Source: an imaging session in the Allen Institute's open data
# Familiar pictures set the level of VIP cell activity, and the pace of a running mouse

A mouse that had learned to watch eight photographs for rewards was shown them again with nothing to gain. It ran for almost the whole hour, covering 1.1 km, and its pace depended on which photograph was flashing: 37 cm/s for one, 23 cm/s for another. In its visual cortex, the inhibitory neurons called VIP cells rose and fell together in nearly the same order. One picture let them stay active for many seconds. Another held most of them at their quietest.

VIP cells are well known for becoming active during running, so the obvious reading is that the pictures moved the legs and the legs moved the cells. That reading fails here. At any given running speed, the difference between pictures was still there at about full size. In this animal the scene itself set a slow, shared level of VIP activity in two visual areas, and the faster signals for which these cells are known rode on top of it.

## The circuit and the experiment

VIP cells, named for the vasoactive intestinal peptide they make, are concentrated in the upper layers of cortex. Other work has shown that they inhibit somatostatin cells, which in turn inhibit the dendrites of excitatory pyramidal cells. Active VIP cells therefore tend to release pyramidal cells from inhibition. Somatostatin cells inhibit VIP cells in return, so the two populations compete. Locomotion favours the VIP side (Fu and colleagues, 2014), whereas high-contrast patterns drive somatostatin cells and suppress VIP cells (Millman and colleagues, 2020).

This session followed 80 VIP cells at once in an adult male mouse, using two-photon imaging of the calcium indicator GCaMP6f at 11 frames per second. Thirty-two lay in primary visual cortex (V1), 150 and 225 µm deep. Forty-eight lay in the neighbouring lateromedial area (LM), 75, 150 and 225 µm deep. Activity is given as ΔF/F, the percentage rise in fluorescence above a cell's own quiet level.

The mouse had been trained to lick when a repeating picture changed. It had seen these pictures in 52 earlier sessions, but this was its first passive session with them, with the lick spout withdrawn. Each picture flashed for a quarter of a second, followed by half a second of grey, and repeated for a stretch of typically 9 s. The hour held 360 such stretches, and 184 flashes were omitted without warning. Five minutes of grey screen came before and after, and a short film repeated ten times ended the session.

I call the pictures A to H, from most to least VIP activity. A is number 62 in the Allen Institute's set, B is 77, C is 66 and H is 85.

## 1. Most cells agree about the pictures

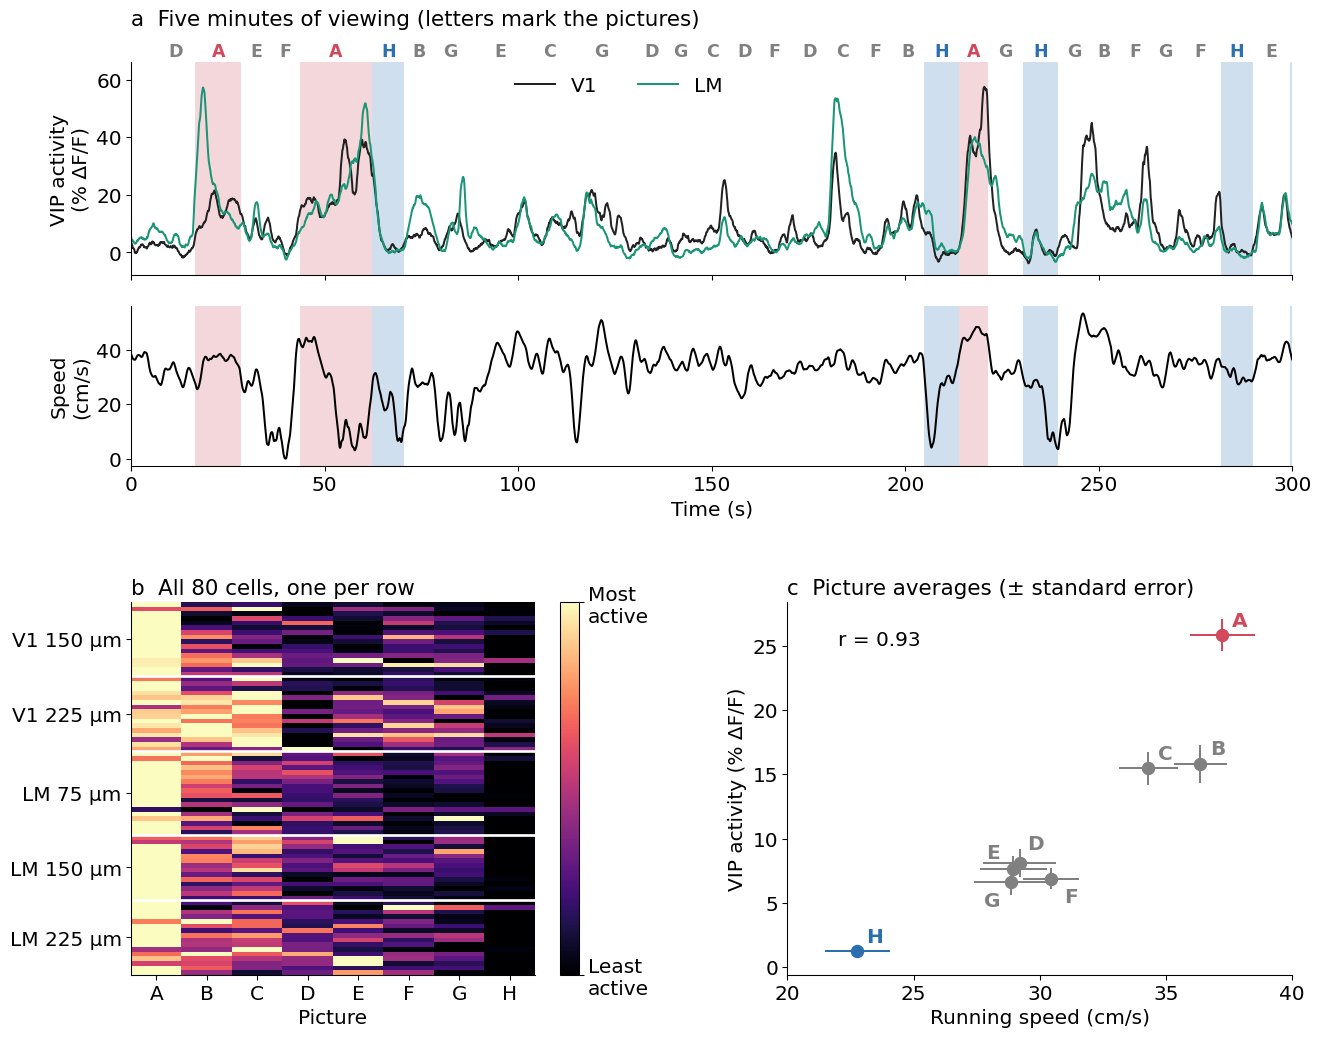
Once a picture had flashed a few times, the VIP population settled at a level that depended on the picture. Measured in the grey gaps between flashes, that level was 26% for A, 16% and 15% for B and C, an indistinguishable 7 to 8% for the next four, and 1% for H. Picture identity accounted for half of the variation in population activity from stretch to stretch. A picture sequence shifted in time never accounted for more than 6%.

The cells did not divide the pictures among themselves. Of the 80, 76 distinguished the pictures, but 55 had A as their favourite and 52 were least active with H, where an even split would give ten each. In each half of the hour, 79 cells were more active with A than with H. The eight levels were alike in V1 and LM (correlation r = 0.93) and in the first and second half hours (r = 0.96). The contrast between A and H appeared at every depth, and it survived removal of the background glow from surrounding tissue and of stray light from the screen.

The agreement was not complete, and the differences between cells carried information. From the pattern across cells in a single grey gap, the picture could be identified 77% of the time in held-out stretches, against 12.5% by chance and 26% from the population average alone.

Are the favoured pictures exciting the cells, or just suppressing them less? In V1, even A looked suppressive. Cells there averaged 45% during the closing grey period, against 29% with A and 1% with H in the preceding ten minutes. In LM, H was also far below the grey level, but A matched it (30% against 29%), and some LM cells were actually excited by A (section 4). The pupil was wider during the grey period, so the comparison is imperfect.

The probable mechanism of the suppression is that pictures recruit somatostatin cells to different degrees, and these hold down VIP cells of every preference. Given the known effect of contrast, my guess is that H is rich in contrast and A is poor in it. The pictures themselves were not available to check this.

## 2. Running speed depends on the picture

The mouse averaged 31 cm/s and was moving 97% of the time. It ran at 34 to 37 cm/s with A, B and C, at 29 to 30 cm/s with the middle four, and at 23 cm/s with H. Across the eight pictures, speed and VIP level correlated at 0.93. The match held in each quarter of the hour (0.77 to 0.92).

The reaction was quick. Speeds after a switch to A and after a switch to H separated within about 0.2 s. By half a second the mouse had lost 7 cm/s for H and gained 3 cm/s for A. Averaged over all switches it slowed by 2 cm/s.

Mice performing this task typically stop running to lick (Garrett and colleagues, 2020), so the braking may be a remnant of training. But a habit of stopping at changes would not explain speeding up for some pictures, or holding a different pace through many repeats. One guess is that a strong visual stimulus both suppresses VIP cells and checks locomotion, by separate routes. Nothing here shows that VIP cells control pace. On the grey screen, when they were highly active, the mouse ran at only 20 cm/s.

## 3. Running and arousal do not explain the picture levels

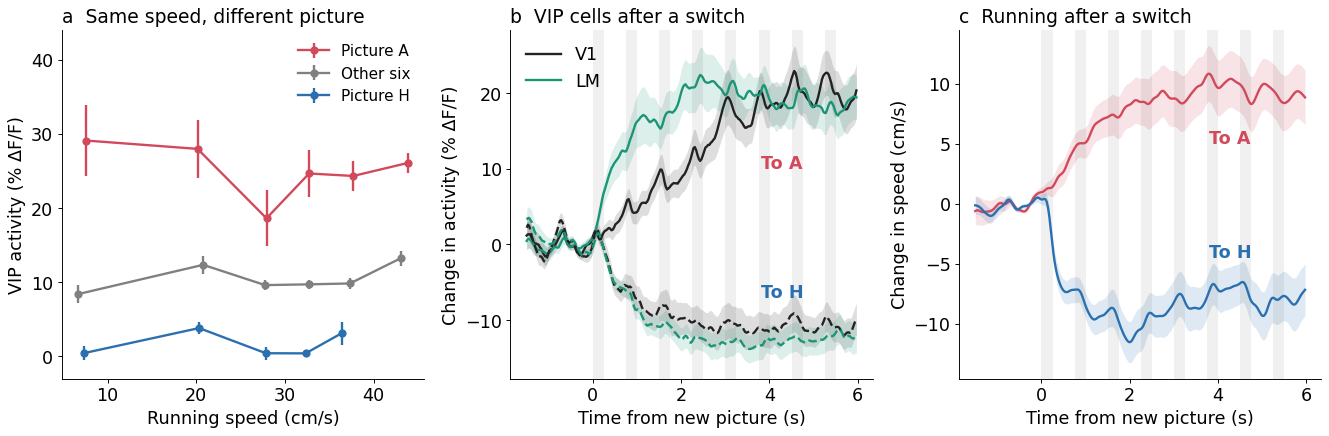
Speed varied enough within each picture to separate the two influences (panel a). When the mouse ran at 30 to 35 cm/s, VIP activity was 25% with A and 0.4% with H. Among stretches of the same picture, faster running brought no more activity overall (r = −0.05), although the link was weakly positive in the first quarter of the hour (0.27) and weakly negative in the last (−0.30).

Picture identity alone predicted 47% of the stretch-to-stretch variation in held-out data. Running, pupil size, eye position and brain movement together predicted at most 26%, even though they carry clues to the picture. Adding them to picture identity raised the figure only to 53%. Allowing for all of them narrowed the gap between A and H from 25 percentage points to 23.

Arousal did seem to play a part of its own. Within a picture, VIP cells were somewhat more active when the pupil was wider (r = 0.24). But average pupil diameter differed by only about 1% between pictures. Average eye position shifted slightly along with speed, by about 3% of the pupil's width.

These cells were not indifferent to locomotion either. In the minute or so that the mouse stood still during the pictures, almost none of it with A, their activity fell to its quiet level. The first showing of the film drove them to 79%, about twice their level on grey, at a modest running speed. During the later showings, when the mouse often stopped and started, they tracked speed (r = 0.61), climbing from 5% at rest to 36% above 30 cm/s, though the pupil rose and fell with them. On the grey screen they barely tracked speed at all.

The link to running may depend on what is in view, but it could also reflect the mouse's changing state over the session. Dependence on the stimulus has been reported for V1 interneurons before, although in that study running did excite VIP cells on a grey screen (Dipoppa and colleagues, 2018). A plausible account is that movement supplies a drive, perhaps through acetylcholine, that was nearly saturated in this steadily running animal. Visual input would then determine how much of that drive was expressed.

## 4. The level takes seconds to build, and for picture A it builds first in LM

After a switch to A, LM cells were halfway to their new level in 0.5 s, before the second flash (panel b above). V1 cells needed 1.9 s and went on climbing through five or more flashes. Across 44 switches, the 95% confidence interval for this lag was 0.7 to 1.9 s. Running reached its halfway point in between, at 0.9 s (panel c). The lead was shared by all three LM depths.

The two areas treated the first flash of A differently. Within half a second it raised the LM cells at 75 and 150 µm by 9 percentage points, against 1.5 when a flash was simply left out. Thirteen of these 32 cells showed the difference individually. So A excited them, rather than merely sparing them. V1 did the opposite, rising by 2 points after A and by 8 after a missing flash.

Suppression showed no such lag. After a switch to H, both areas were halfway down in 0.7 to 0.8 s. When A gave way to one of the five weakest pictures, activity took about four flashes to settle, some of which may be lingering calcium.

The switch as such, the event that used to earn a reward, mattered little. Averaged over pictures, the first flash of a new one raised activity by about one percentage point. Fourteen cells showed a reliable increase, twelve of them in LM. What counted was which picture had arrived.

The indicator blurs timing, but it is the same in both areas and is unlikely to explain the lag. Feedback from LM might gradually recruit V1, but LM had no reliable lead with B or C, which argues against a general rule. More probably, each patch of cortex starts from the part of the picture it sees, which for A excited this patch of LM and restrained this patch of V1. The two might then drift towards a common level as the balance between VIP and somatostatin cells shifts over repeated flashes.

## 5. Deeper cells ramp between flashes, on top of the picture level

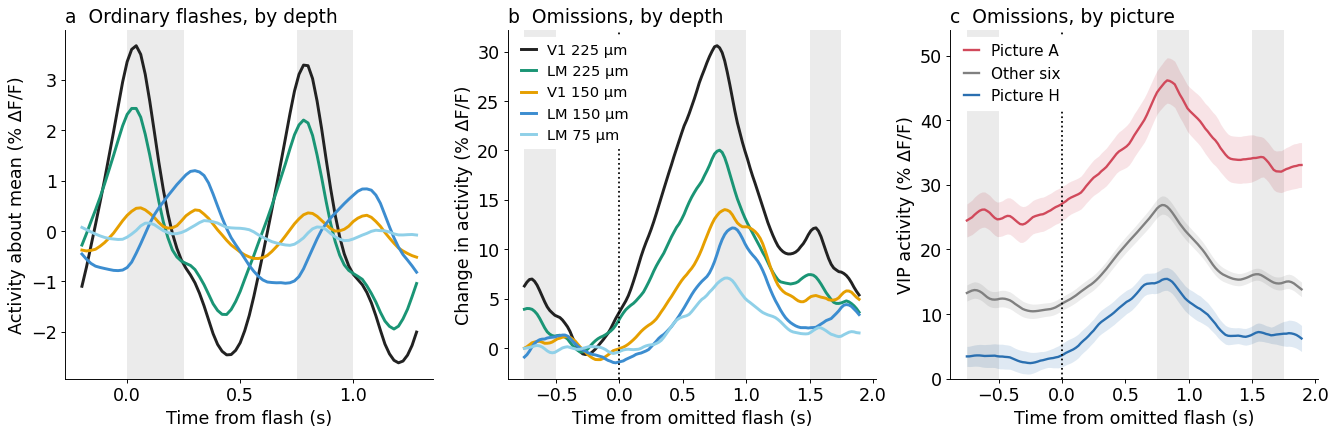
With familiar pictures, VIP cells are known to ramp up between flashes, drop when the picture appears, and ramp further if it is omitted (Garrett and colleagues, 2020). Here that behaviour depended strongly on depth (shaded bars mark flashes). At 225 µm, 25 of 32 cells ramped during the ordinary gap, in similar proportions in V1 and LM. At 75 and 150 µm only 10 of 48 did. In LM at 150 µm the rhythm was roughly reversed, with 10 of 14 cells rising during the flash. The shallow cells were not simply giving poor signals, since they separated A from H about as strongly as the deep ones.

Omissions excited 56 of the 80 cells and suppressed none. The rise averaged 21% in the deep cells and 8% in the shallow ones. Deep cells reached half their peak about 0.35 s after the flash was due, and shallow cells at 0.5 to 0.6 s. The mouse did not change speed. Cells that ramped most in ordinary gaps responded most to omissions (rank correlation 0.73), and the deep cells' rise was under way before the flash was due.

This looks like recovery from the previous flash, which continues until another flash interrupts it. It needs no signal of surprise. Electrical recordings in the same task also found visual cortical firing ramping straight through the moment of omission (Nitzan and Buzsáki, 2025). Shallow cells may recover too slowly to show it in a half-second gap, perhaps because they are a different VIP subtype.

The ramp and the picture level added together, though only roughly (panel c). An omission raised activity by 15 points during A and by 11 during H, and across all eight pictures the rise ranged from 9 to 19 points, the largest being with D. Even at its peak, the omission response during H stayed below the ordinary level during A. This counts against the simplest version of the suppression account. If a single brief inhibition produced both effects, a missing flash should release the cells most during H and bring the levels together. There seem to be two processes, one that recovers within about a second and one that outlasts a missing flash, though lingering calcium may exaggerate its duration.

## 6. Neighbouring cells surge together, across depths

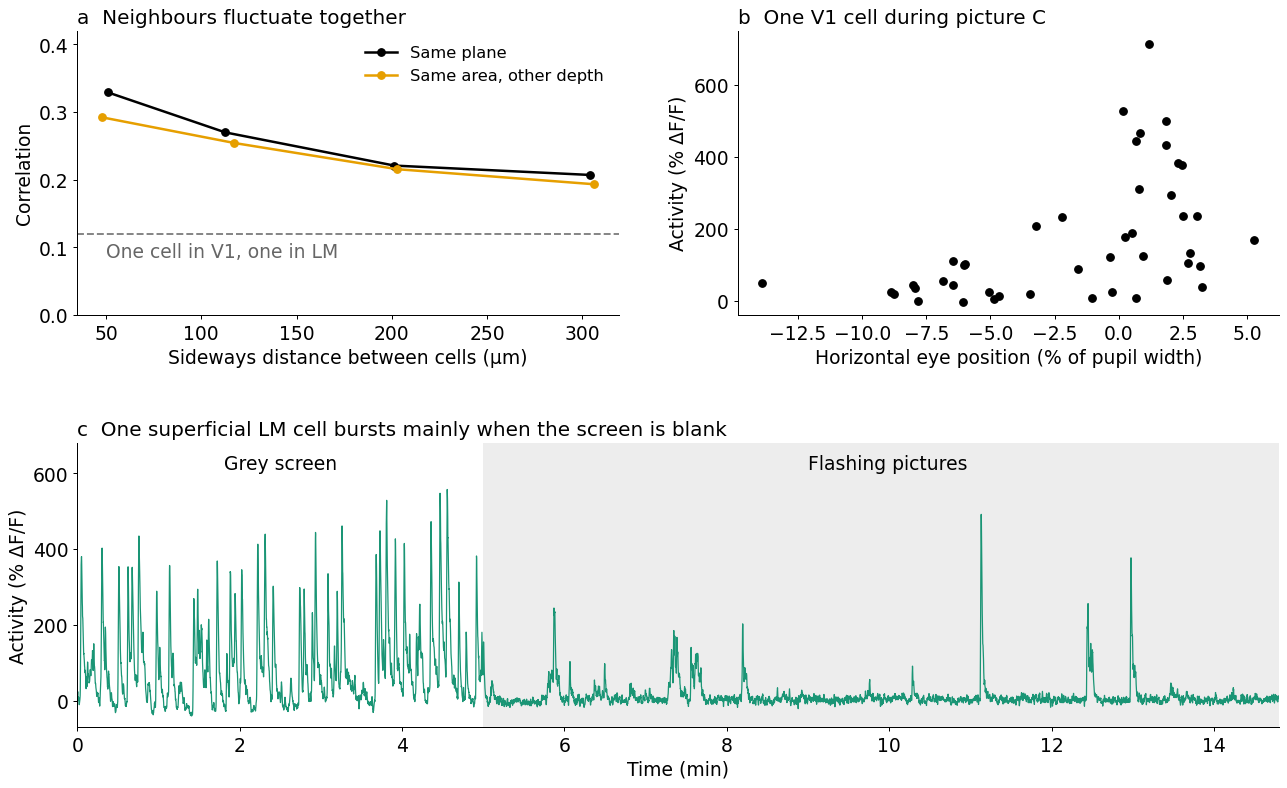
With the effects of picture, running, pupil and eye position set aside, VIP cells still fluctuated together (panel a). Cells at different depths but within 75 µm of each other sideways correlated at 0.29. Beyond 250 µm this fell to 0.19, and between V1 and LM to 0.12. Time-shifted traces gave zero. Pairs the same straight-line distance apart were about equally correlated whether or not they shared a depth, so there was no sign of columns. The gradient remained when cells lying almost directly above one another were left out, so it is not the same cell seen twice.

At times the shared activity became a surge, with at least half of an area's cells in the top tenth of their range for two seconds or more. V1 had 19 surges in the hour and LM had 25, typically lasting 3 to 4 s and recruiting about 70% of cells. Time-shifted traces produced none, even when each cell kept its picture preferences. Eighteen of the LM surges and seven of the V1 surges came during A, and none in either area came during H. About two in five included an omitted flash. In 24 of the 44, the other area never recruited half its cells. It usually rose too, however, on average by a little under half as much.

A brain-wide arousal signal could supply the part common to both areas, but alone it would not produce the dependence on distance. VIP cells appear to act in loose neighbourhoods, which could release one patch of cortex from inhibition more than the next. Shared excitatory input could do this. So could a local runaway, in which VIP cells silence the somatostatin cells that restrain them, something that would be easiest under a weakly suppressing picture.

## 7. A few cells show the extremes

One deep V1 cell was far more selective than the population. It averaged 166% with C and 119% with A, but 6% or less with four other pictures, while the tissue around it stayed below 5%. Its response to C ranged from nothing to about 700% between stretches and was largest when the eye sat near its usual position (panel b; rank correlation 0.56). It may be driven by a small feature that gaze shifts move out of its receptive field. The link weakened to 0.29 once speed, pupil and time were allowed for, so this is only a suggestion.

A cell 75 µm deep in LM behaved like a detector of blank screens (panel c). It produced large bursts six times a minute during the opening grey period, 0.7 times a minute during the pictures, and four times a minute when the grey returned. Fading of the indicator cannot explain that recovery. The cell may have an intrinsic tendency to burst that visual input holds in check.

Another cell at the same depth went from 3% with H to 90% with A, yet ignored omissions entirely. The slow picture signal can therefore exist in a cell without the fast ramp.

## What this adds up to

In this mouse, VIP activity had three parts: a level set by the picture and shared across V1 and LM, a ramp between flashes carried mainly by deeper cells, and surges lasting seconds that were often stronger in one area than the other. Averaging over pictures would hide the first, although the span from H to A was nearly twice the average omission response. It would also be easy to credit that span to running.

This is one session in one unusually steady runner, with one field of view at each depth. Somatostatin and pyramidal cells were not recorded, so every mechanism above is an inference. If the usual wiring applies, the pyramidal cells of this cortex were processing some familiar pictures under more dendritic inhibition than others, set by the picture over the preceding few seconds.

